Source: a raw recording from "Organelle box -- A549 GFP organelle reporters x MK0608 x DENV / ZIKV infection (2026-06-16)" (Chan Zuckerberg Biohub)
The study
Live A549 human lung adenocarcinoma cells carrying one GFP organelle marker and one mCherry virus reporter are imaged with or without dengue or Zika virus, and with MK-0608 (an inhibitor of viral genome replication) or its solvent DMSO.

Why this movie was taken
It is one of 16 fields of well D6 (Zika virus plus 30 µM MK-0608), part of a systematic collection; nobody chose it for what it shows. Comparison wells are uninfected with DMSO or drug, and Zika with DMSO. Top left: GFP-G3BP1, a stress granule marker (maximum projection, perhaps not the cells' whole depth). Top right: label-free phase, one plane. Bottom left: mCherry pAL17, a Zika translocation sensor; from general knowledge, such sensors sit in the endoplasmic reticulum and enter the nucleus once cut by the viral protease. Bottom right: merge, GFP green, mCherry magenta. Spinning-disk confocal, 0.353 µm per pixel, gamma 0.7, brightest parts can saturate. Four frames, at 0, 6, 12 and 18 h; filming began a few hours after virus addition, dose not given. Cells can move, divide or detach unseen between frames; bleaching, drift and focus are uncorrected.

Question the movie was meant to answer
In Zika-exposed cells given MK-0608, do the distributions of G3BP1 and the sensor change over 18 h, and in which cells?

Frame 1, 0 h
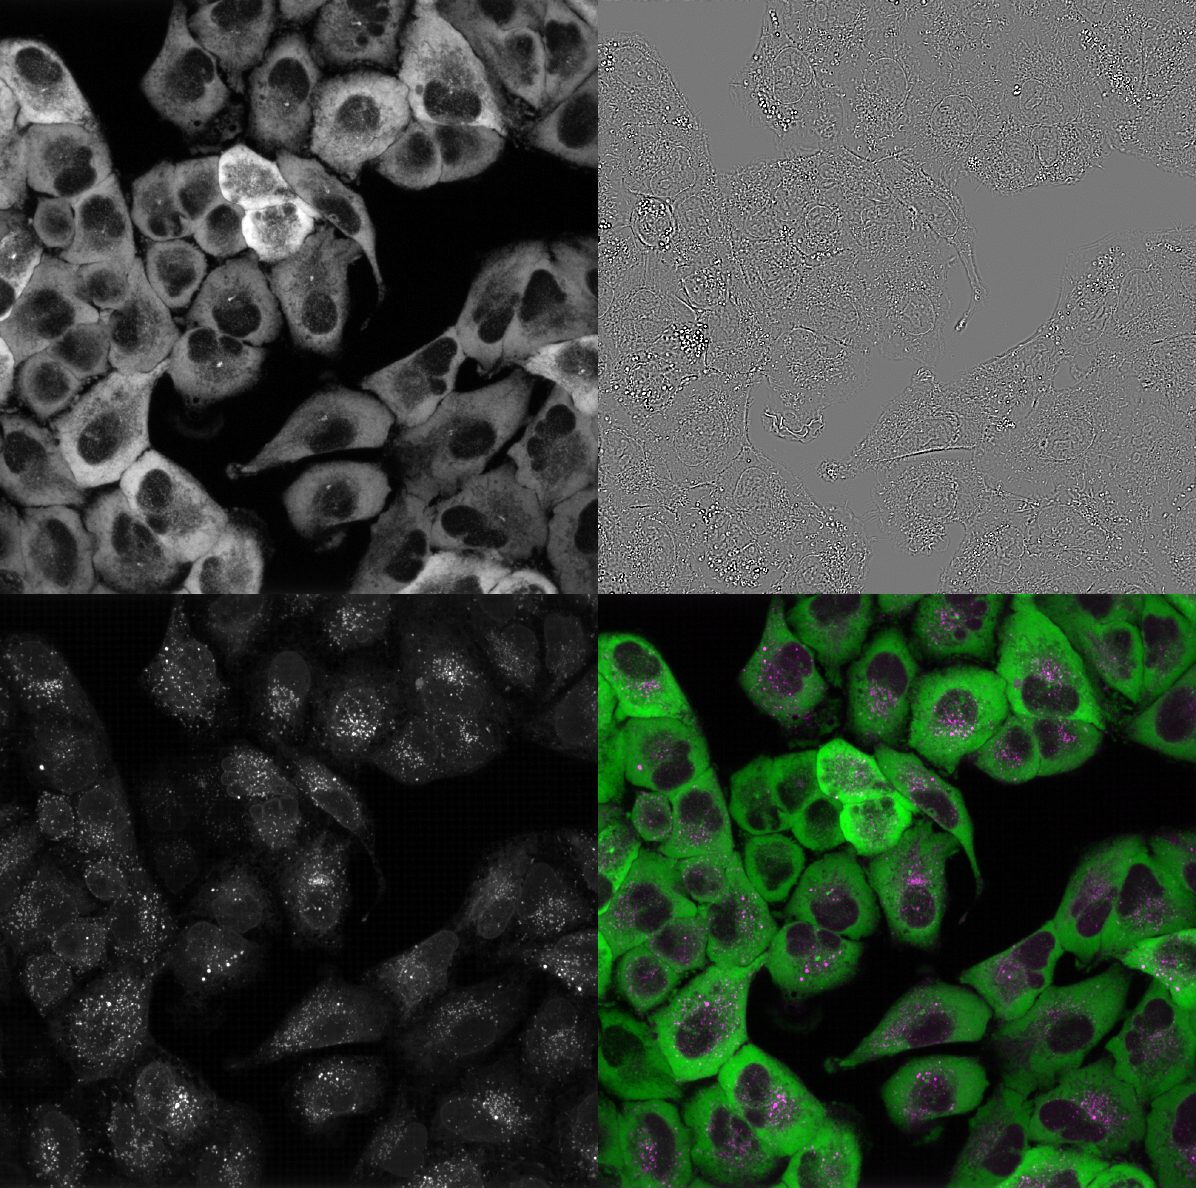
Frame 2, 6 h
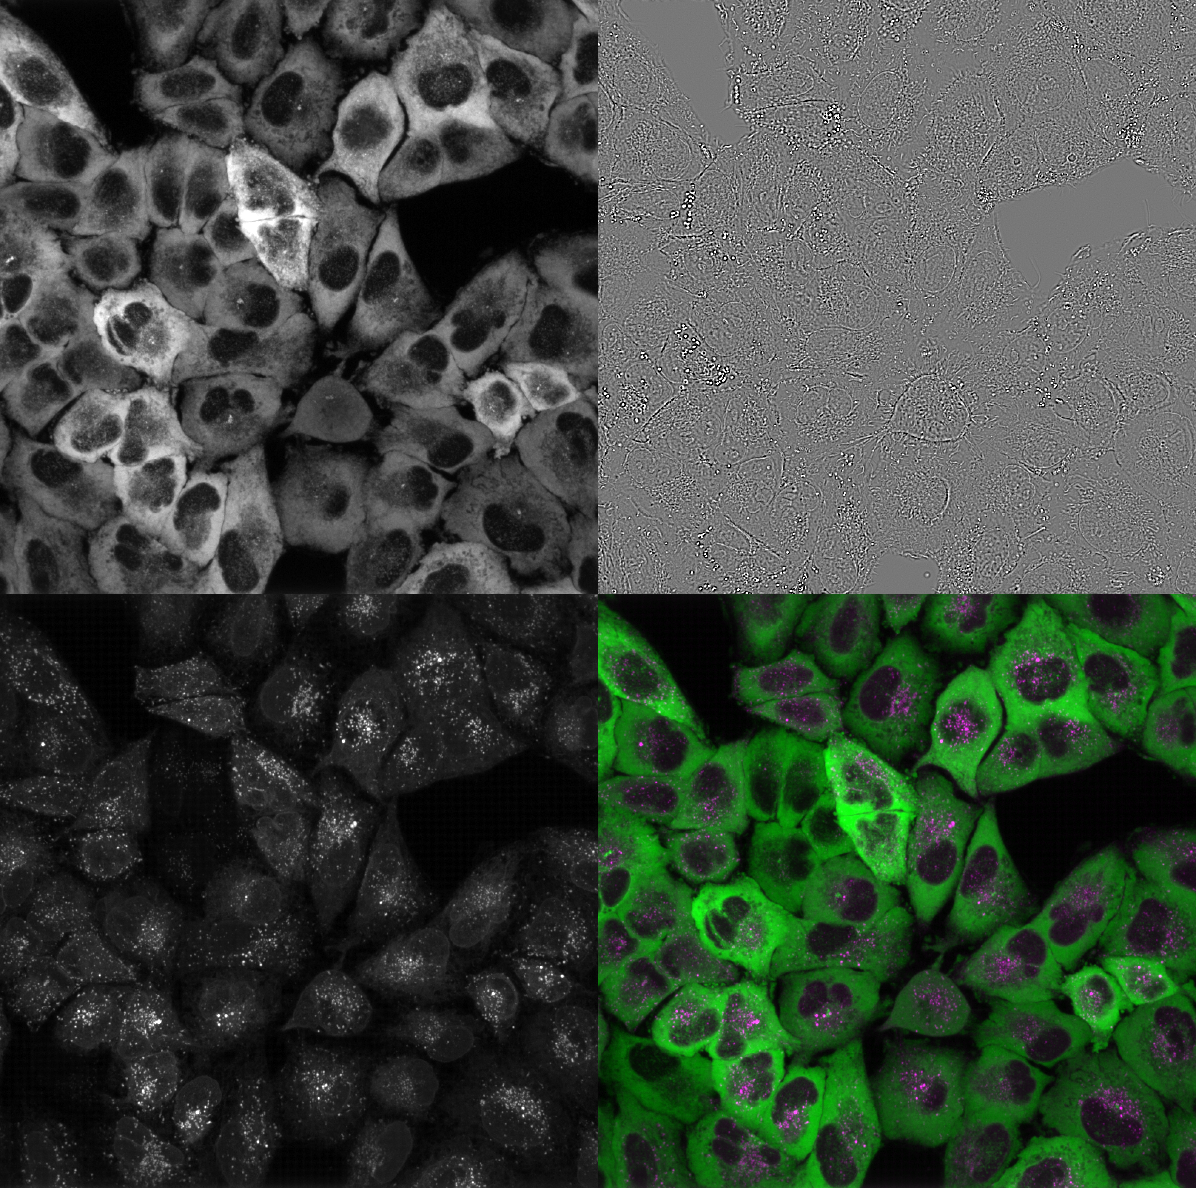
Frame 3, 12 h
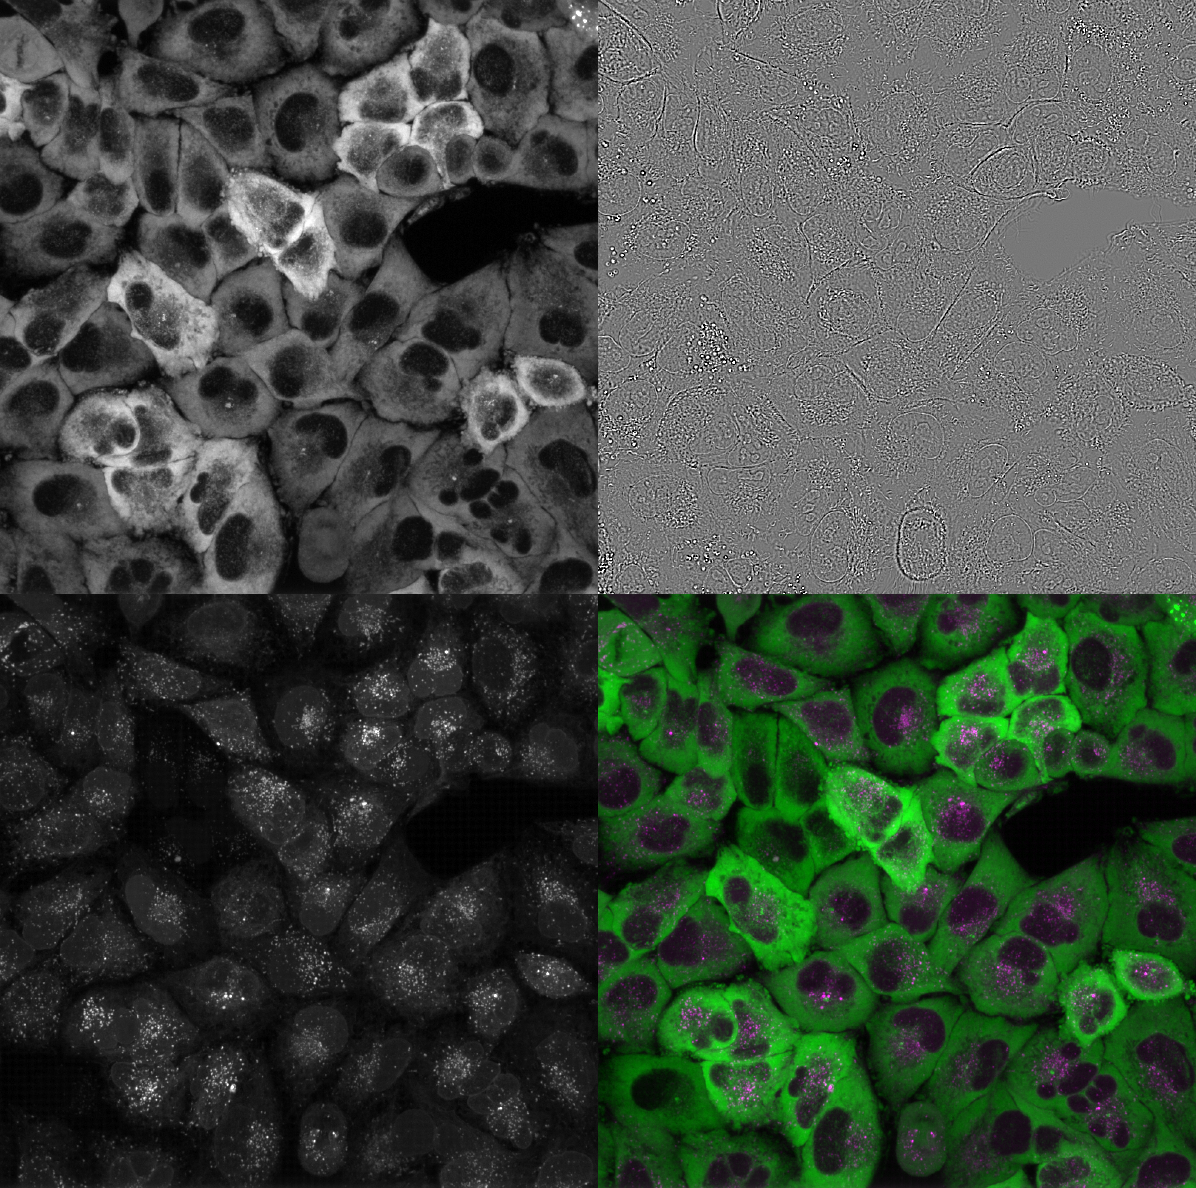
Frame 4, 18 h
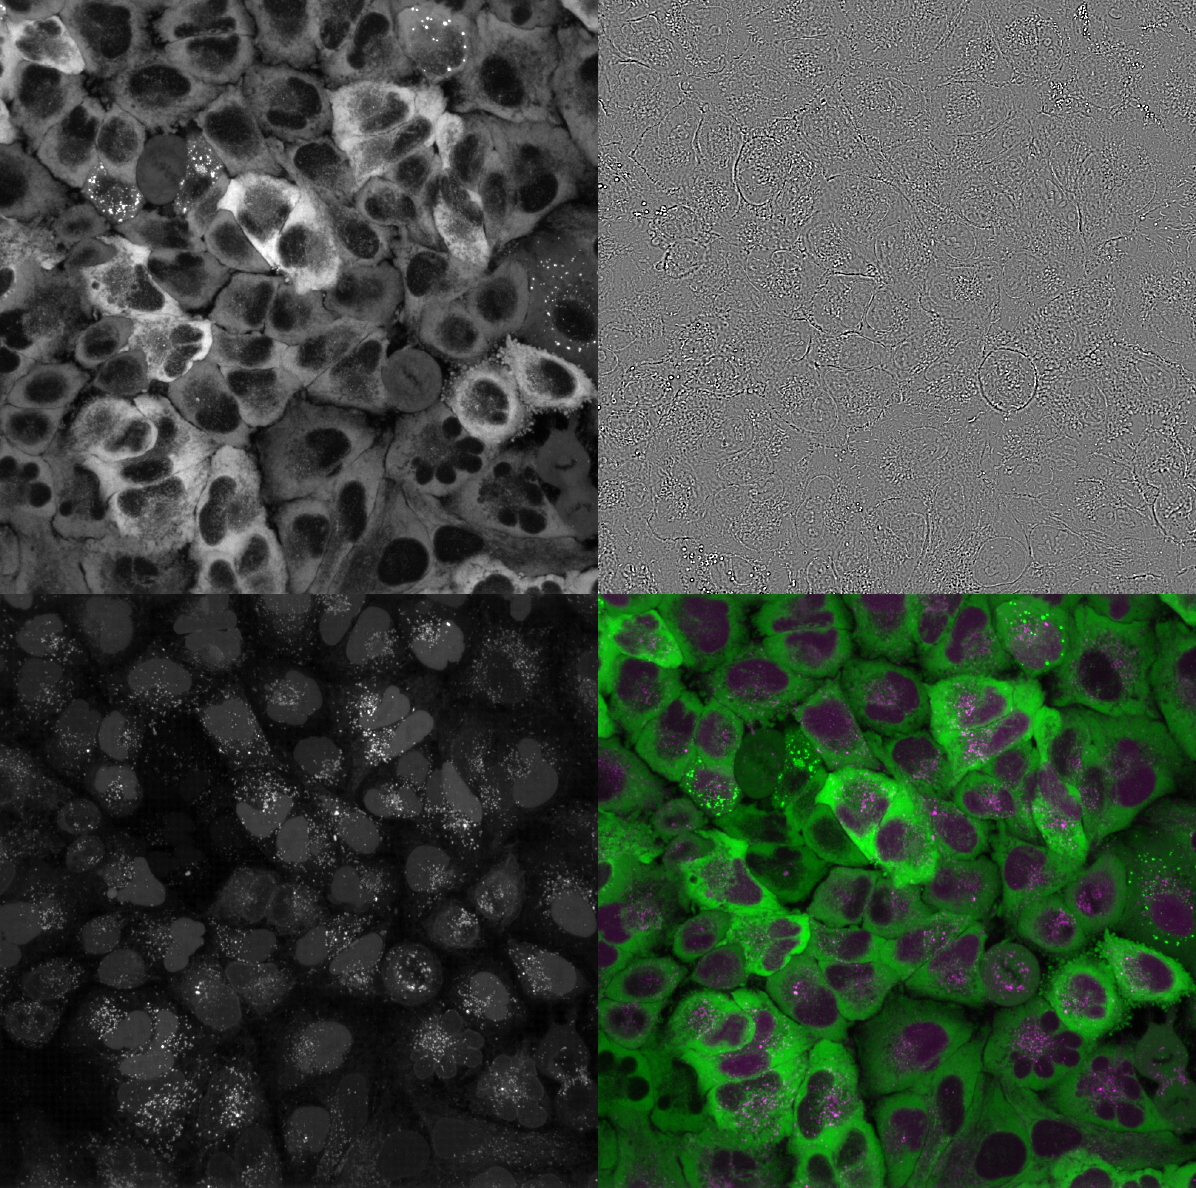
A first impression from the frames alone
Viral protease breaks through MK-0608 in most cells within a single 6 h interval. The frames show sensor mCherry moving from reticulum to nuclei in most cells between 12 and 18 h, although an inhibitor of viral RNA synthesis is present. The note counts are about 20% of measurable nuclei at 12 h and 60% at 18 h. A change this broad and this close in time looks more like a delayed first round of infection than like spread from a few foci, since the filled nuclei do not form one expanding patch. Inference: residual replication slowly reaches a protease threshold, or the drug loses effect with time through uneven conversion to its active triphosphate, or through decay. Translation of the incoming genomes alone could also add up to enough protease in a sensitive sensor. Each explanation predicts a different time course.

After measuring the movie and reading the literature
Antiviral delays Zika sensor switching, not prevents it
In two fields of one well of Zika-exposed lung cells given the antiviral MK-0608, 22 of 34 scored nuclei had filled with a viral-protease sensor by 18 hours of filming against 5 of 54 at 12 hours, about one 6-hour frame later than without the drug, while none of 36 uninfected nuclei scored at 12 or 18 hours had filled.

The cause could not be tested: there is one well per condition, no viral RNA or NS3 measurement, no uncleavable sensor and no denser filming. What follows separates what is seen from what is inferred.

Zika's protease is expected to release this sensor from the endoplasmic reticulum into the nucleus. MK-0608 blocks viral RNA synthesis, so less protease should be made. The first reader saw most nuclei fill between 12 and 18 h despite it.

The filling is real. In condition-masked crops, this field gives 0/7, 1/13, 4/31 and 11/17 filled nuclei at 0, 6, 12 and 18 h. An automatic ratio, with its cut-off set on 349 uninfected nuclei, gives 6/40, 5/55, 9/52 and 33/67. It reads 15% at 0 h, so it cannot resolve the 12 h minority, and it puts 18 h at half, not a clear majority. A second field of the same well agrees: 1/23 at 12 h, 11/17 at 18 h.

It goes with virus. Uninfected nuclei score 0/14 at 12 h and 0/22 at 18 h, drug included; automatically 3/119 at 18 h.

The solvent control changes the meaning. Two infected fields without drug fill one frame earlier: 1/45 at 6 h, 24/33 at 12 h, 14/15 at 18 h. Drug-treated cells at 18 h (22/34) resemble untreated ones at 12 h. So the drug appears to be working: it postpones the switch. Masked scoring puts the lag near 6 h, automatic interpolation near 9 h; the 6 h grid cannot decide. A steep rise in one interval is not special to the drug. Neighbouring nuclei showed no detectable clustering, in a weak test. Saturation is negligible, and projection alone should not produce even fills only in infected wells.

The best explanation, inferred, is incomplete inhibition: slow replication until enough protease accumulates. In Vero cells this compound had EC50s of 9.6 to 20 µM by yield and CPE, which fits; but antigen was almost gone at 11 µM, which does not fit easily. A lower virus dose in that well, loss of drug, and protease from incoming genomes alone remain open.

The archive has no paper. The nearest opened paper tests this drug on Zika in bulk; another times a similar reporter in dengue-infected cells. What is left as new is small: a lag of about one frame, in two fields of one well, in a comparison the experiment was designed to make.

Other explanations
1. Lower effective virus dose or other well difference in D6: about 10%. One well per arm, untestable here. Gross cell cover was similar (0.60-0.78 at 0 h across all six fields).
2. Drug losing effect with time (decay, uneven activation): about 10%, overlaps the main explanation; needs replenishment.
3. Protease from incoming genomes without replication: about 7%. For: dimmer late fill. Against: timing depends on the drug arm (5/54 v 24/33 at 12 h), so a drug-sensitive step sets it in most cells. Not excluded.
4. Spread from a few foci: under 5%. Neighbour test in D6_14 0.74 v null 0.71 (p 0.19) at 12 h and 0.51 v 0.49 (p 0.30) at 18 h; D6_2 0.72 v 0.68 (p 0.13) and 0.56 v 0.51 (p 0.12). No detected clustering, but every value leans above null, automatic labels are noisy and power is low.
5. Infection-induced leakage or pore damage instead of cleavage: under 5%. Reticulum dims as nuclei fill, as release of an anchored reporter predicts; no uncleavable sensor.
6. Drug toxicity or nonspecific cleavage: under 2%. Uninfected drug field masked 0/12 at 18 h, automatic 1/68.
7. Optical or projection artefact: about 1%.

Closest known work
Nearest opened: PMC4862633 (passages), the same compound (7DMA = MK-0608, identity from general knowledge) against Zika. Same: partial dose-dependent inhibition, RNA synthesis starting at 10-12 h, drug effective if added up to about 10 h, disease delayed in mice. Differs: bulk RNA, antigen and plaque assays in Vero cells, no live sensor, and near-complete antigen block at 11 µM.
PMC9640912 FlavER (opened, passages): ER-anchored, protease-released nuclear reporter; dengue, U2OS cells for the assays read, imaged every 20 min, translocation from about 8 h, per-cell half-maximum times, dead protease gives no release. Differs: no polymerase inhibitor in passages read.
PMC7157815 (opened; drug terms gave no match; abstract): yellow fever reporter for translation of incoming genomes, bears on rival 3.
Not opened, abstracts only: PMC5697845 (dengue NS3 biosensor); PMC7354628 (nucleoporin cleavage in dengue and Zika).
Left as new: only the one-frame lag of sensor filling under MK-0608 in these A549 fields.

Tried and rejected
First segmentation included gaps between cells and put up to 41% of uninfected nuclei above ratio 1.5; replaced. The replacement still flags 7/34 uninfected nuclei at 6 h in A6_1 and 6/40 and 8/43 at 0 h in D6_14 and C6_11.
My earlier draft said vehicle was 28% positive at 6 h and the lag 6-9 h. A second masked round found 1/45 at 6 h, so the 28% is mostly false positives; 9 of those 45 were doubtful, which may be early partial filling. The claim is narrowed to about one frame.
Masked samples exclude crops judged not to be nuclei (55 of 320), a choice that could bias fractions. Clustering was not detected, weakly tested. G3BP1 granule cells at 18 h were seen but not counted. Single-cell onset is not claimed.

